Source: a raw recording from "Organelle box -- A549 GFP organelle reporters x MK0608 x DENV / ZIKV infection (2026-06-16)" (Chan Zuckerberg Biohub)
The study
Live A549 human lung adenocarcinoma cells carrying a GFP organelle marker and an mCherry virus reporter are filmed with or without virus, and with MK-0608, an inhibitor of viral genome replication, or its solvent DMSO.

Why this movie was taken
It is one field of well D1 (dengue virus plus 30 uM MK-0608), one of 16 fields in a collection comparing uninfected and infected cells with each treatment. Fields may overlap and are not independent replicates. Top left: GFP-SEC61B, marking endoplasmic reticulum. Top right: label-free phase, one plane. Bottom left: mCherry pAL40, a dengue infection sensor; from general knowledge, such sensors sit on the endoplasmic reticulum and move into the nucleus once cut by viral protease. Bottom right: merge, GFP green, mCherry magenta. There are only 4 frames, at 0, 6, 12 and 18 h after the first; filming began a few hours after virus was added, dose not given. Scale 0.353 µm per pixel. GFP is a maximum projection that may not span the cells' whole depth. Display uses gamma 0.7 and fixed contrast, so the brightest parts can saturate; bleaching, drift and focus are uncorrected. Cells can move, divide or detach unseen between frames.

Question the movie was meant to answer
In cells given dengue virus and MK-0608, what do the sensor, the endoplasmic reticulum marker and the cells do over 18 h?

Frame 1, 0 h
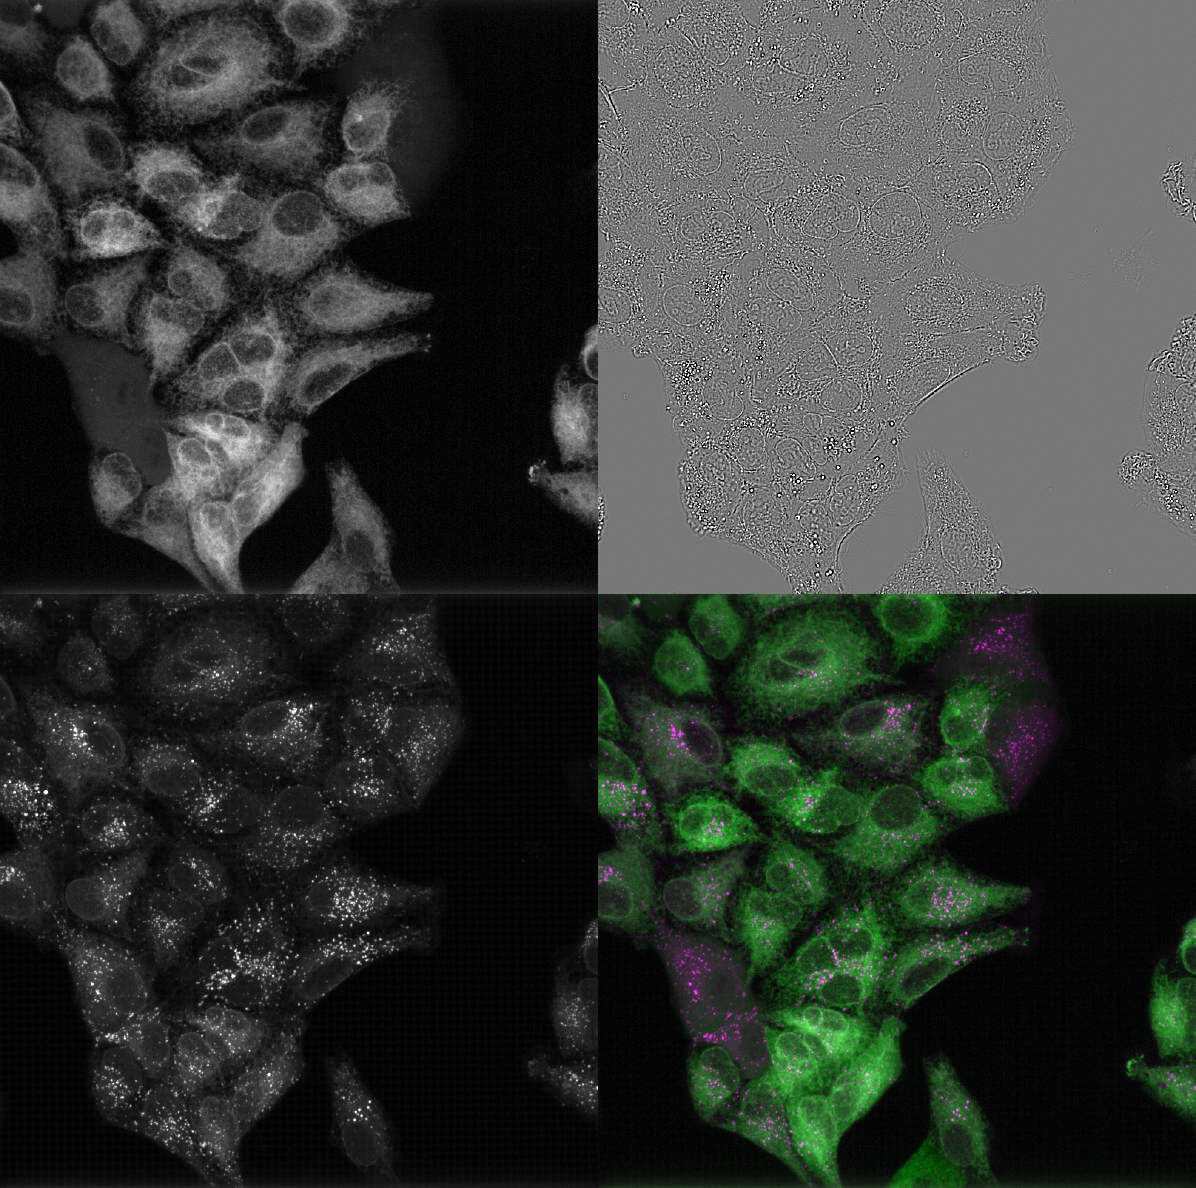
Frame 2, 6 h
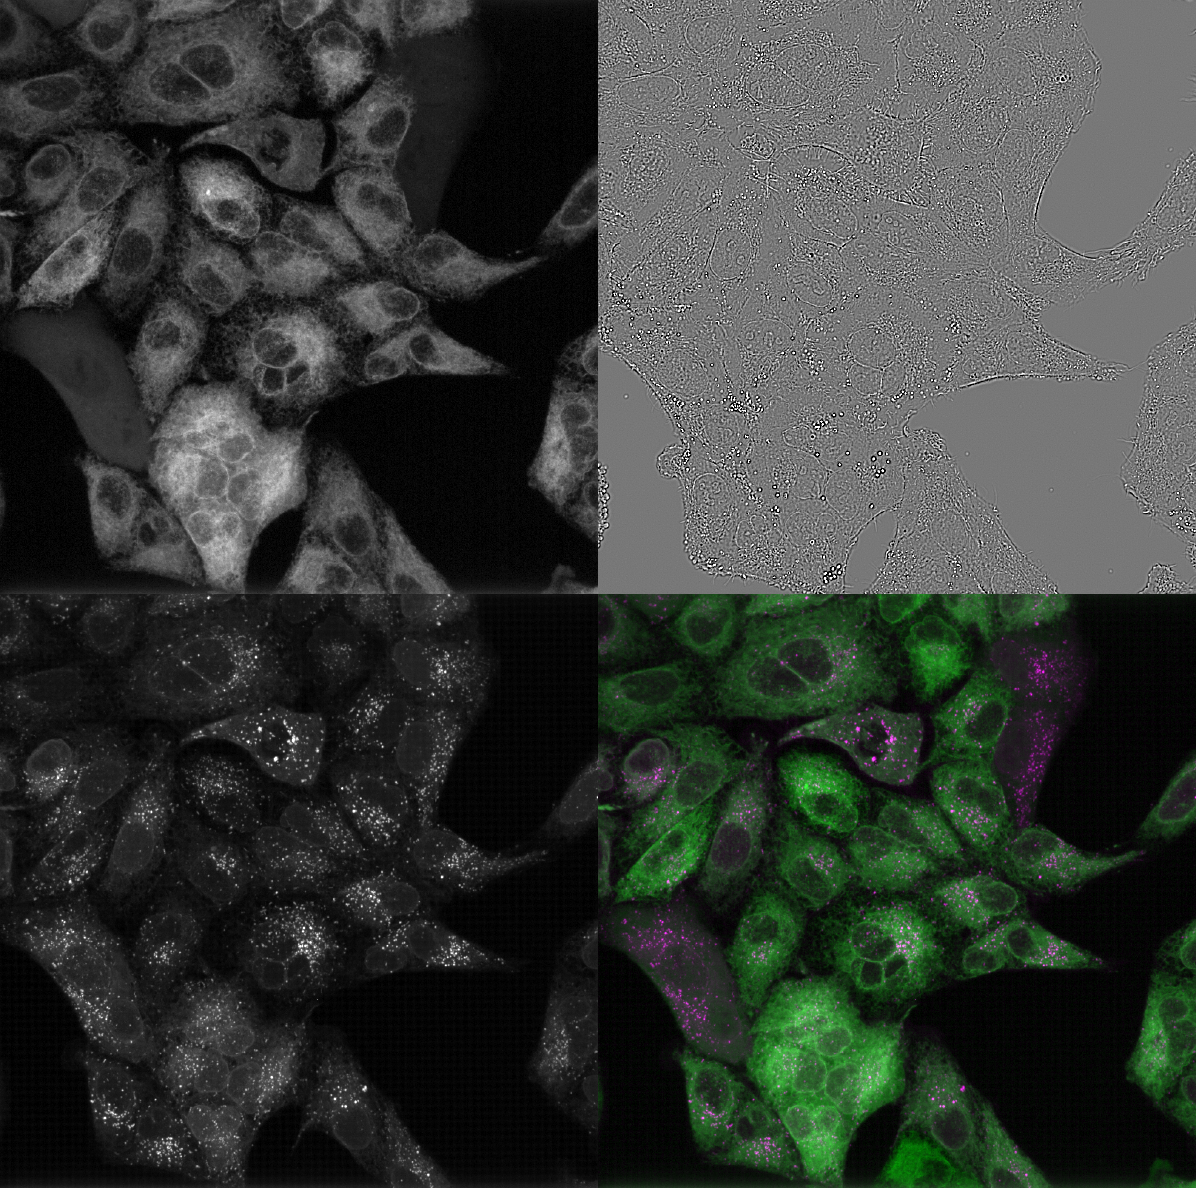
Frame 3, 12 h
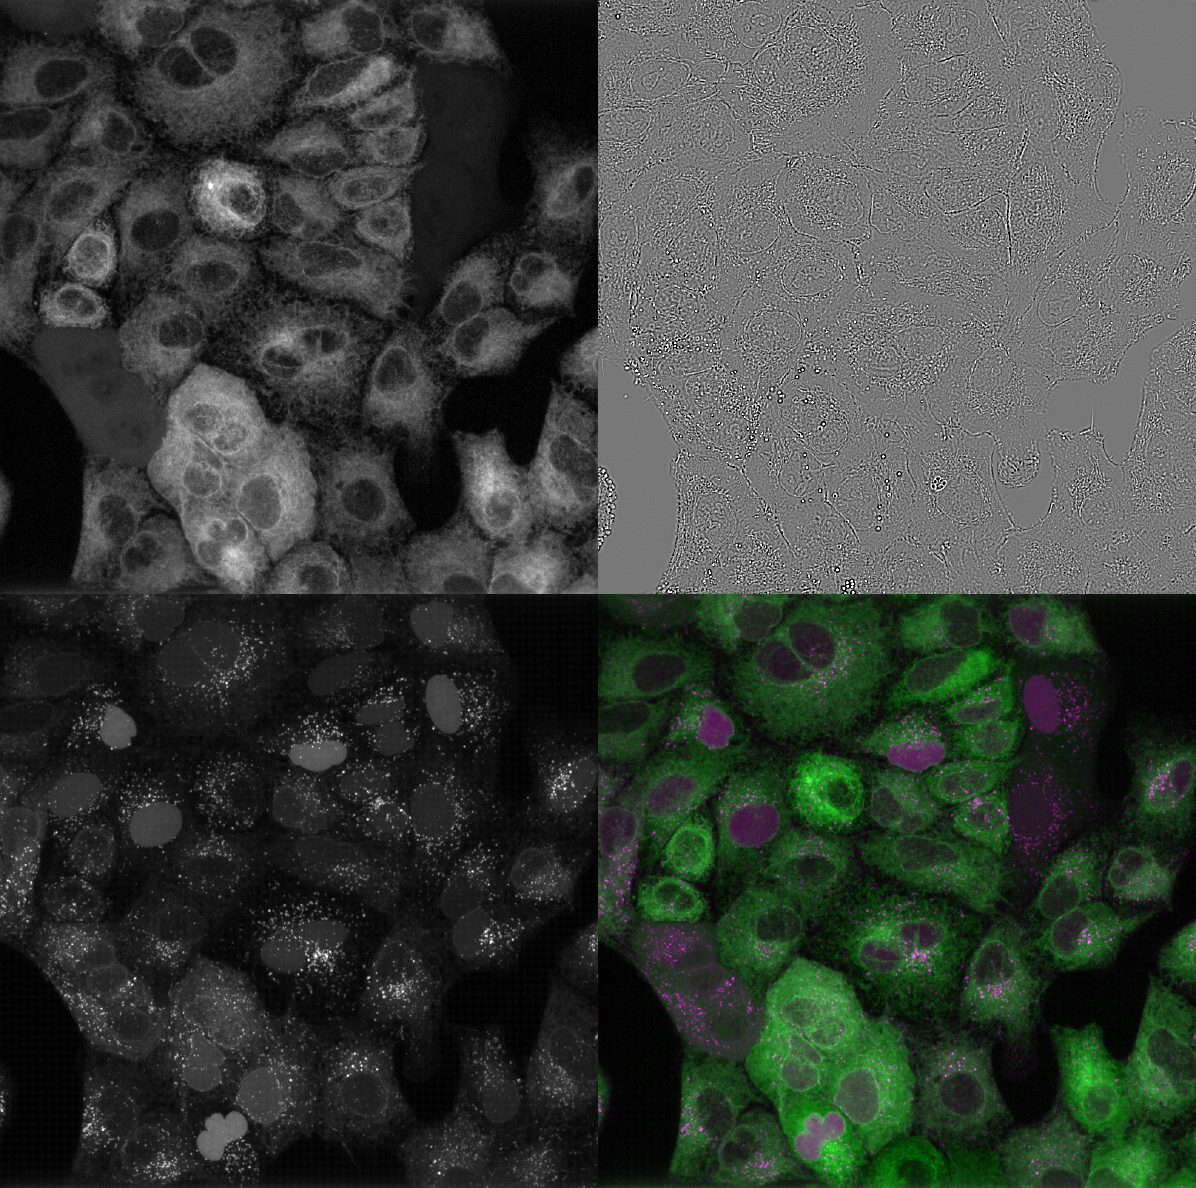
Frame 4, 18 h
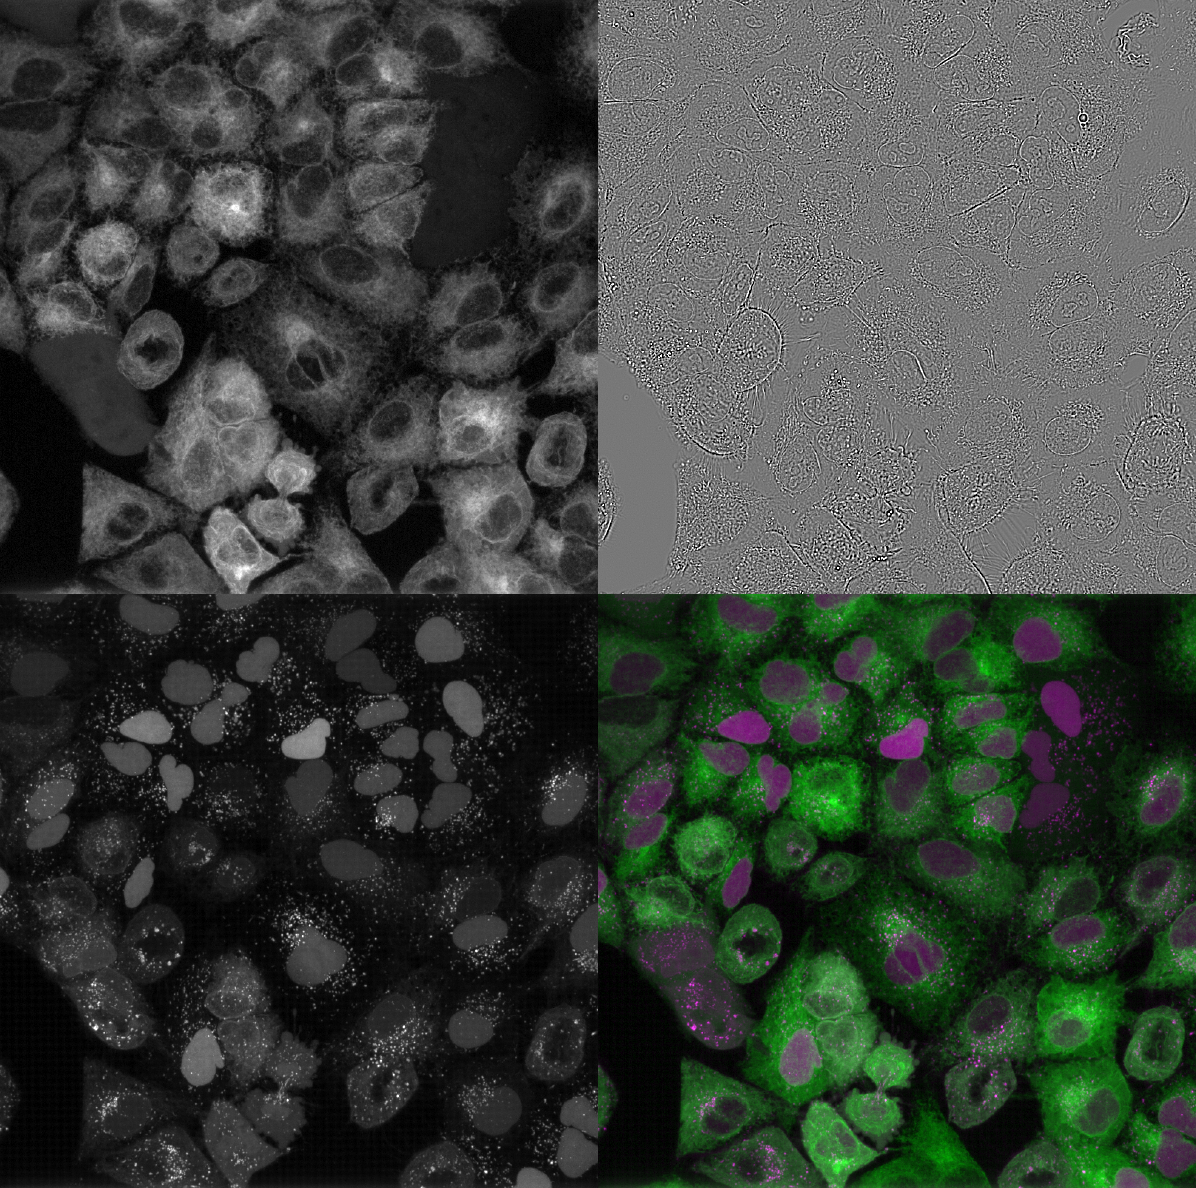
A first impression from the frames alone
Sensor release becomes common under MK-0608 while the ER stays ordinary. Seen: no nucleus is strongly filled at 0 or 6 h, a subset is filled at 12 h and about two thirds at 18 h. Most filled cells still have SEC61B networks, intact nuclear rims and only small juxtanuclear foci. Notes on the comparison wells: dengue with DMSO releases earlier and gathers SEC61B into large masses, while uninfected wells stay mostly unfilled. Inference: viral protease activity and ER gathering may need different amounts of viral product. Protease from incoming genomes or low-level copying could be enough to cut the sensor but not to rebuild the ER. The ER may also simply lag release by several hours, so an 18 h cell here may match an early DMSO cell.

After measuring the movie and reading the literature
Drugged dengue cells trip sensor, keep normal ER
In one well of dengue-exposed cells given a drug against viral copying, the infection sensor still entered many nuclei about six hours late, but by 18 h only 4 of 51 measured sensor-filled cells had a strongly clumped internal membrane network, against 44 of 61 six hours earlier without the drug; why is untested.

What these data cannot test comes first. No viral RNA, protein or protease activity was measured, there is no dose series, each condition is one well, and filming stops at 18 h. The cause is therefore inferred.

The sensor is an ER-anchored mCherry that, by general knowledge, enters the nucleus once viral protease cuts it. With dengue and MK-0608, strong nuclear filling was at background at 0-6 h, seen in 5 nuclei at 12 h and in 26-27 at 18 h in each of two fields. By eye about 40 of 60 nuclei in the main field were filled at 18 h. Dengue with DMSO released about one frame earlier (7-10, then 31-40 nuclei), and uninfected fields gave 0-3 detections.

Filled DMSO cells gather SEC61B into bright juxtanuclear masses by 12 h. Filled MK-0608 cells mostly keep a reticular ER with intact rims, a minority having a small focus. The concentration index exceeded 3 in 4 of 51 filled MK-0608 cells at 18 h and 44 of 61 filled DMSO cells at 12 h. The result held across nine ring and percentile settings.

Does the ER merely lag? At equal nuclear brightness the difference remained in all four bins. In hand-linked cells seen 6 h after first being visibly filled, the index rose by more than 1 in 0 of 8 with MK-0608 and 5 of 7 with DMSO. Against this, the count ending above 3 was 2 of 8 and 5 of 7 (p=0.13), newly filled cells in the two arms did not differ detectably (p=0.14), and the linked DMSO cells started somewhat higher. Nuclear brightness is also a poor clock. A fixed six-hour shift is disfavoured; a stretched delay is not excluded.

Could the imaging create this? Contrast and projection are the same in all wells, and clipping lowers the DMSO values. A maximum projection can change apparent clumping in thick cells, so the absolute index is not trusted, but uninfected fields show no comparable masses.

My best reading is that residual viral product under the drug cuts a catalytic, accumulating sensor but is too little to rebuild the ER. A need for RNA replication itself is a live rival.

No paper accompanies the record. FlavER pairs the same readouts and finds they rise together; JNJ-A07 already separates polyprotein cleavage from dengue membrane remodelling. What is left is a live-cell case with a nucleoside inhibitor, from one well: real, but largely an expected dose effect.

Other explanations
1) Delay or stretched time course, same programme (25%). For: release is one frame late; newly filled DMSO cells often look ordinary and do not differ detectably from newly filled MK-0608 cells (p=0.14, n=15 and 10); some MK-0608 cells have small foci. Against a fixed 6 h shift: over the next 6 h the index rose >1 in 5 of 7 DMSO cells and 0 of 8 MK-0608 cells, including 3 DMSO and 6 MK-0608 cells that all began below 3. A stretched lag is not excluded; filming ends at 18 h.
2) ER gathering needs RNA replication itself (12%). For: the drug targets replication. Against: expressed nonstructural proteins alone form replication-type membranes (pIRO-D, PMC11271582). Not separable here.
3) Well difference unrelated to the drug, such as a lower effective dose of virus in D1 (5%). One well per arm cannot exclude it; a lower dose would also delay release.
4) Direct drug effect on ER or SEC61B-GFP (2%). Uninfected MK-0608 cells have ordinary ER, which does not test whether the drug blocks gathering.
5) Imaging artefact (1%). Against: uninfected wells do not fill; fixed contrast; clipping works against the difference. Projection could alter the size of the ER index but is common to all wells.

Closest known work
Nearest: PMC9640912 (opened), FlavER, an ER-anchored protease-released nuclear reporter with an ER marker; in live DENV-infected U2OS cells release begins about 8 h after infection and nuclear signal correlates strongly with perinuclear ER signal. Same pairing of readouts; no replication inhibitor in the passages read. Left as new: the two readouts appearing apart under a polymerase inhibitor, in one well.
PMC11271582 (passages read): JNJ-A07 blocks DENV vesicle-packet formation with virtually no effect on polyprotein cleavage. Same principle that protease function and membrane remodelling separate; differs in drug target (NS4B), method (plasmid expression, electron microscopy) and scale.
PMC3366941 (passages read): early DENV ER rearrangement requires viral protein synthesis; fixed cells, no replication inhibitor in passages read.
PMC10754076 (passages read): ZIKV gathers ER into perinuclear main replication compartments, resembling the DMSO masses; bortezomib hinders their formation.
PMC6714791, PMC8540793 and PMC4862633 (not opened, search abstracts only): TBEV replication compartments without RNA replication; VCP in DENV replication organelles; 7DMA (MK-0608) against ZIKV.

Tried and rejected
Watershed segmentation followed cytoplasm and was dropped. A fill ratio of 2 gave up to 12 detections in an uninfected frame, so 3 was used. Field-wide mass area did not separate the arms in early frames; late values were 8.9-12.4% in DMSO-dengue, 2.2-2.9% in MK-0608-dengue, but 5.5-7.9% in uninfected DMSO, so it was not relied on. GFP-hole detection misses many strongly filled nuclei; its filled fractions (27-64%) are not used. Nuclear brightness is not a clean clock: it did not correlate with ER index in MK-0608 18 h cells (rho -0.14, p=0.33) or positively in DMSO 12 h cells (rho -0.24, p=0.06). Linked cells were chosen by hand with later frames in view, DMSO cells from one field only; links are approximate, some cells may have divided, and selection bias is possible. The ring may include neighbouring cells.

